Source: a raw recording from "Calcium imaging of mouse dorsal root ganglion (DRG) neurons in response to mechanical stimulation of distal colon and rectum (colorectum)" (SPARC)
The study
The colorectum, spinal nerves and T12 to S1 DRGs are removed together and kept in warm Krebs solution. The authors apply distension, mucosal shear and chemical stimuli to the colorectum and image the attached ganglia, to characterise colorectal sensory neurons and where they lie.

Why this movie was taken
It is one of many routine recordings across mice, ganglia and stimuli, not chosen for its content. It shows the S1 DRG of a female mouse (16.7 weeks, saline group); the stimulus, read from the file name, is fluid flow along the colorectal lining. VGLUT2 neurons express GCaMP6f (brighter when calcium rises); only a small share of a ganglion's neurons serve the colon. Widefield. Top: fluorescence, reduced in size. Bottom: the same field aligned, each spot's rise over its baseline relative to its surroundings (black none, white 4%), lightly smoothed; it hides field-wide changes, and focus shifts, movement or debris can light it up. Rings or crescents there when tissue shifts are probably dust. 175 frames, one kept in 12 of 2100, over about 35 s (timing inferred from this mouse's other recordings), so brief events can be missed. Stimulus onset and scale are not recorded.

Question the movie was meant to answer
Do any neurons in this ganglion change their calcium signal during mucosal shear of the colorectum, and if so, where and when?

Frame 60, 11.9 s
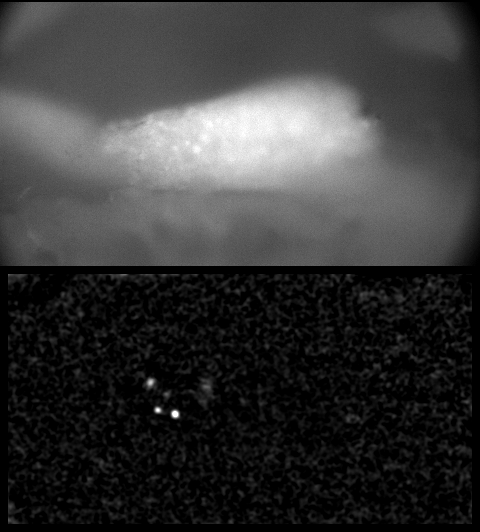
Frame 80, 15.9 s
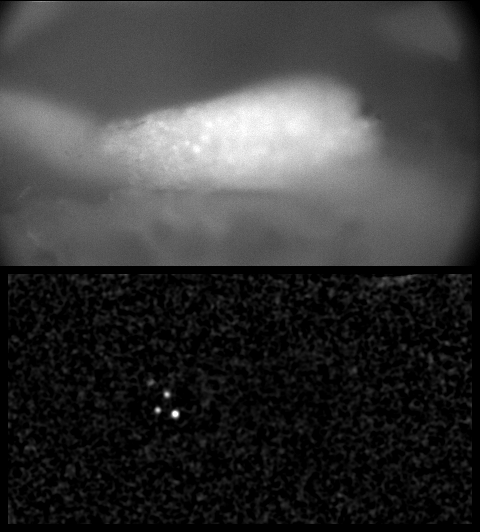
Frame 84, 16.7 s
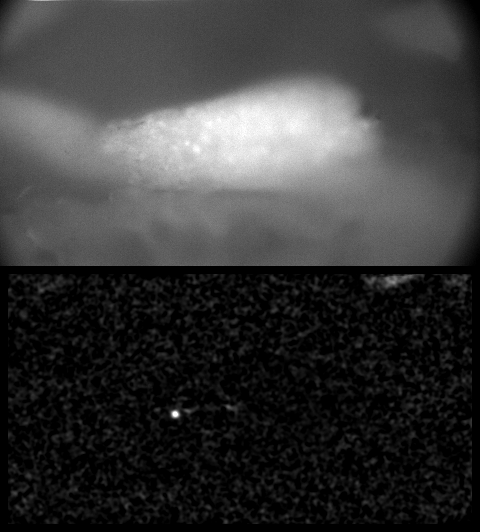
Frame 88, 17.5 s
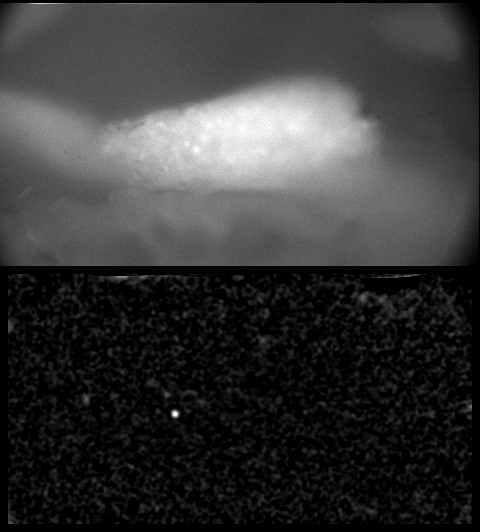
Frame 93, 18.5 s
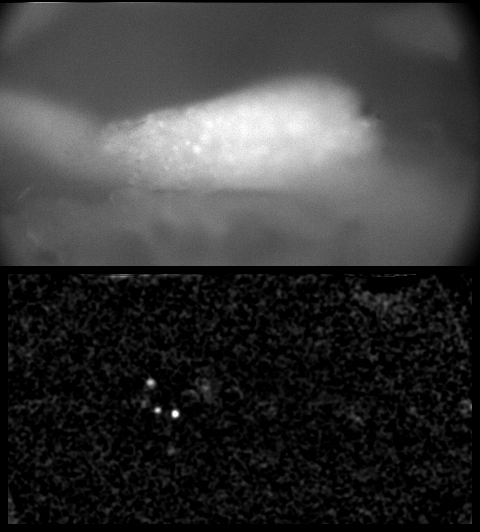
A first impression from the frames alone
The strongest neuron keeps its signal through one rest only, after the second pull. At 16.7-17.5 s this soma stays at or near the top of the scale with the ganglion recoiled, while its three neighbours fade within about a second. The same cell went quiet after the first, third and fourth pulls. If the steps were of rising strength, an after-discharge should not be confined to step two. Just before, it had sagged at about 15 s and recovered fully by 15.9 s, close to the start of the recoil. The late rebound may be a burst linked to unloading, or to a contraction of the gut wall, rather than simple persistence (inference).

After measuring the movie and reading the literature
Gut sensory neuron sometimes fires through stimulus gaps
One sensory neuron wired to the mouse colon kept its calcium high through the short pause after the second gut stretch, but over three recordings it did so in 4 of 9 pauses and not always after the same stretch, so this looks like patchy extra firing rather than a special effect of step two.

What could not be tested comes first: there is no pressure trace, no valve timing and no randomised order, so the cause stays open. Gap 2 persisted in 2 of 3 runs, which counts somewhat against my reading.

Sensory neurons of the colorectum usually brighten with each stretch of the gut and dim when it empties. The first reader saw the strongest cell of this S1 ganglion stay bright through one pause only, after the second pull.

That is in the pixels. In the unclipped fluorescence the cell sits at 0.7, 5.9, 1.4 and 0.1% above baseline in the four rests. The rest-2 excess is 4.9%, against a maximum of 0.5% in 264 placebo discs, and peaks on the same pixel as the response itself. When this cell does fade it takes 0.6-0.8 s; in rest 2 it shows no clear decay. It must have gone on firing (inference). The suspected fresh upstroke exists, from 3.3% at 15.1 s to 7.1% at 15.9 s, the only such rise away from a step onset. It leads the visible recoil by about 0.6-0.8 s, which argues against unloading as its trigger. Sparse sampling blurs that timing but cannot make the plateau.

Uniqueness holds in this movie but not across recordings. Over three distension runs the same cell kept at least half its peak in 4 of 9 gaps: gap 2 here, gaps 2 and 3 in lyr1_2, gap 3 in lyr0_2, where it is out of focus. Two clear neighbours did so in 0 of 18. Lyr1_2 is a separate run, since another cell behaves oppositely in it. In a second mouse one cell bridges gap 2 but not gap 3, and another peaks after the final offset. The cell also departs from the stimulus the other way, fading before recoil in step 3 and during step 4.

The best reading is irregular firing set off by distension but loosely tied to it (about 70%), counted in one cell. Wall contraction is a plausible driver because muscular afferents are reported to answer it, but this is untested. A special effect of step two is about 12%.

The stimulus label is probably wrong: four steps of nearly 5 s match the graded distension in the Methods, while the _3 movies show one long displacement.

The paper's text, as read and searched, does not mention firing between steps; figures were not available. Irregular and contraction-driven firing is known, so this is a modest new case of a known kind.

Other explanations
1. Step-2-specific after-discharge: about 12%. For: gap 2 in 2 of 3 runs. Against: gap 3 in 2 of 3 runs; gap 2 fails in lyr0_2 (0.21; A is out of focus there).
2. Burst triggered by unloading: about 10%. For: A rises during gap 3 in lyr1_2; cell b of 20201008 climbs from 4.3 to 10.9% across the final offset and peaks after it. Against: here the upstroke leads visible recoil by about 0.6-0.8 s, and b also begins rising before its offset. Valve times are unknown, so it is not excluded.
3. Wall contraction, as the driver under the best explanation: about 35%, a sub-case. For: such afferents are reported to respond to contraction. Against: B and D fall at the same time. Not testable here.
4. Clipping hiding ordinary clearance: under 3%, excluded by the unclipped trace.
5. Motion, focus or dust: under 3%; placebo maximum 0.51% against 4.87%, same peak pixel, similar position in rests 1-3.

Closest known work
Nearest: PMC6288476 (opened in passages), a review stating that muscular afferents respond to contraction as well as stretch; it gives no single-cell record of a gap bridged between distensions. Left as new: only a count, 4 of 9 gaps in one S1 soma.
PMC7991386 (opened, source): same preparation and stimuli; sorts cells by which steps they answer; no gap firing in the text read.
PMC6513768 (opened in passages): same lab, 791 afferents, 5-s steps; no after-discharge terms found.
PMC5298880 (opened in passages): irregular spontaneous firing in human rectal nerves; multiunit, human, no distension gaps.
PMC3791392 (opened in passages): maintained stretch of mouse rectal endings with muscle paralysed; no gaps.
PMC13254814 (opened, word search only): bladder; no match.
PMC4983623, PMC4226564: abstracts only.

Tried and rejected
High-passed registration followed camera dust, so recoil was timed from mean brightness and low-frequency displacement. A's correlation between main and lyr1_2 (0.70) reflects shared onsets and cannot show independence; cell E (-0.5) was used.
My first version said cell d of 20201008 carries through two gaps, from its clipped map; unclipped it is one gap (0.69) with 0.40 in the next. Cell e there is dropped: its unclipped trace matches the map poorly (0.39). Step windows in that movie were placed by eye.
Left out of the neighbour count: C (small, erratic) and G (blurred); G's ratios reach 0.62-0.72 in lyr1_2 and 0.62 in one lyr0_2 gap, but at signals of 1.2% or less.
Excerpting (one frame in 12, about 0.2 s) cannot create a five-frame plateau but blurs onset timing. The lower map's temporal smoothing and clipping do not enter the kinetics.
Six searches found no report of this gap firing; two on mechanoreceptor classes added none.

